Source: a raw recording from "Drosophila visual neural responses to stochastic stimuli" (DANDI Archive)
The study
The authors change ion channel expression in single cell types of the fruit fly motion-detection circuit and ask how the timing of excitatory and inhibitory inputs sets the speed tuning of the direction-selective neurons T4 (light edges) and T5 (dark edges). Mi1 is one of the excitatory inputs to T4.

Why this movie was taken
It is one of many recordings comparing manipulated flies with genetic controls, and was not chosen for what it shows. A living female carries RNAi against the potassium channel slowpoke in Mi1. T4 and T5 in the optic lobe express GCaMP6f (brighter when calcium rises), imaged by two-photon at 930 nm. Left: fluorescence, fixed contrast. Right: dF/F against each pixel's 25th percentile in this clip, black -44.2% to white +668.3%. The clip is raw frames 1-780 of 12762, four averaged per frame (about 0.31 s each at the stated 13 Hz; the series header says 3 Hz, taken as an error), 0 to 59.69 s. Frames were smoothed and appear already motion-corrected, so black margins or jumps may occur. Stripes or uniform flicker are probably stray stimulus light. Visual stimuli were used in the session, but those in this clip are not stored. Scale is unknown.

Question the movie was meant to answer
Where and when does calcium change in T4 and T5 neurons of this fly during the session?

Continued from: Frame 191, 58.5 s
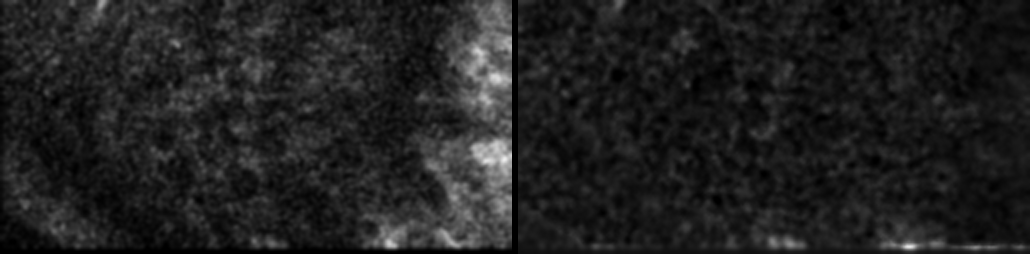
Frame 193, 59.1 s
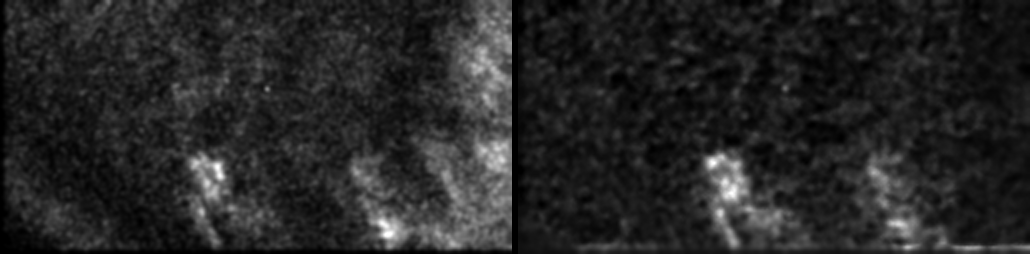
T4/T5 processes are now clearly in a fifth calcium response, and it is moving inward. By 58.8 s both border sites have grown well into the neuropil, too far to be artefacts of the field's margin. By 59.1 s the deeper patch has faded while an intense looped, beaded arbor lights up farther in. The partner beside the densely labelled tissue keeps a weaker border spot and sends a band of activity inward. Both direction and the two paths match the first response, and the stray-light background is rising as it was then, so a bright edge crossing the same part of visual space is the likeliest cause, with T4 the probable responder. The dense tissue blurs somewhat, but focus cannot easily explain such local rises.

A thin, straight neurite ending in a small knob is active at 58.8 s, and the arbor appears around its tip 0.3 s later. They probably belong to one cell or close neighbours, with the neurite perhaps carrying depolarisation to its terminal, though dendrite and axon cannot be distinguished.

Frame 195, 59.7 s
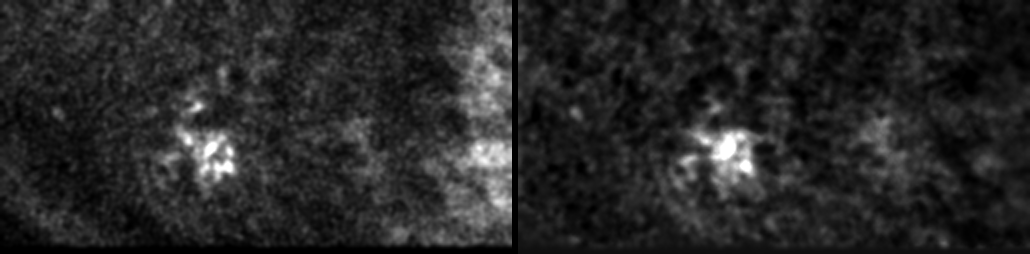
T4/T5 activity peaks in the deeper cluster, and the clip ends before this fifth response does. By 59.4 s the looped arbor of 59.1 s has become a compact, intense mass a little farther in, and a weaker two-lobed patch is recruited just beyond it. The neurite leading to the arbor fades meanwhile. Calcium therefore builds among the arbors as it clears from the linking process, perhaps because the arbor has denser synaptic input or calcium channels, or because neighbouring cells now add to it.

The partner loses its border spot and keeps only a diffuse patch farther in, so the inward advance continues in both, fitting motion across visual space.

By 59.7 s the mass looks like separate knots with side branches, and the neurite is gone. The densely labelled tissue shifts too, so tissue movement probably explains part of this last change. Rising stray light points to a bright edge and so to T4, but the cells are not identified. Without a matched control or stimulus record, no effect of slowpoke loss in Mi1 can be inferred.

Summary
T4 and T5 cells compute motion direction retinotopically, and GCaMP6f reports their calcium. They spent most of the minute near rest, broken by five sweeps that each crossed the visible neuropil in about 2–4 s. The first (about 10.5–13 s, after a border spot from about 9 s) and the weaker second (22.5–24.6 s) began at the same border and moved inward. The third (about 32.3–36 s) and the weaker fourth (45.8–48 s) began at the far border and ran the opposite way. The fifth began at 58.5 s, repeated the first and was unfinished at 59.7 s. Sites lit as earlier ones faded, so successive retinotopic neighbours driven by moving edges probably explain the sweeps. Calcium returned to near rest after each completed sweep, so slowpoke knockdown in Mi1 is not accompanied by lasting T4/T5 activation here. Tissue jumps were small beside the sweeps.

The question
Largely answered for where and when. Calcium rises in restricted arbors along two parallel paths, in linking fibres, and, in the first and third sweeps, in oblique strands and a rim of tissue across a dark gap (peaks at 12.6–13.2 and 33.2–34.5 s). The densely labelled tissue stayed nearly in place as strands and rim rose, and their order reversed with the sweep direction, so focus does not explain them. Brightness at the far border at 36.6–40 s stays uncertain. In other flies of the dataset, including a control with the Mi1 driver alone, sweeps came at nearly the same times and in the same directions, which makes spontaneous activity unlikely. One further control had a different response pattern. The clip covers only the first minute, the stimulus is not stored, and single flies with different fields of view cannot show an effect of slowpoke knockdown on speed tuning.

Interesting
First, strong sweeps came as stray screen light was rising (from about 8, 32.5 and 56 s) and weak ones as it was falling (about 22–26 and 45–50 s). Bright edges driving T4 and dark edges driving T5 would explain this, as T4 and T5 prefer those edges (PMC5582866). Confidence is moderate, because the light is indirect evidence. The stimulus log, or driver lines for T4 or T5 alone, would test it. The same strong–weak alternation in the Mi1-driver control means it need not come from the knockdown.

Second, the two directions used different bands: the first, second and fifth sweeps ran mainly along an outer pair, the third and fourth between them. Lobula plate layers each receive T4/T5 axons of one preferred direction (PMC5582866), and diagonal motion can excite more than one (PMC5047565), so the bands may be pairs of layers. That bands differ is fairly secure; their identity is a guess. Edges in the four cardinal directions with a layer marker would test it.

Third, the rim responded in the strong sweeps but not the second or fourth, here and in the Mi1-driver control. It may contain T4 dendrites in the medulla, with the strands as their axons, but it could be lobula or simply poorly driven in weak sweeps. Confidence is low. A larger field with a neuropil marker would test it.

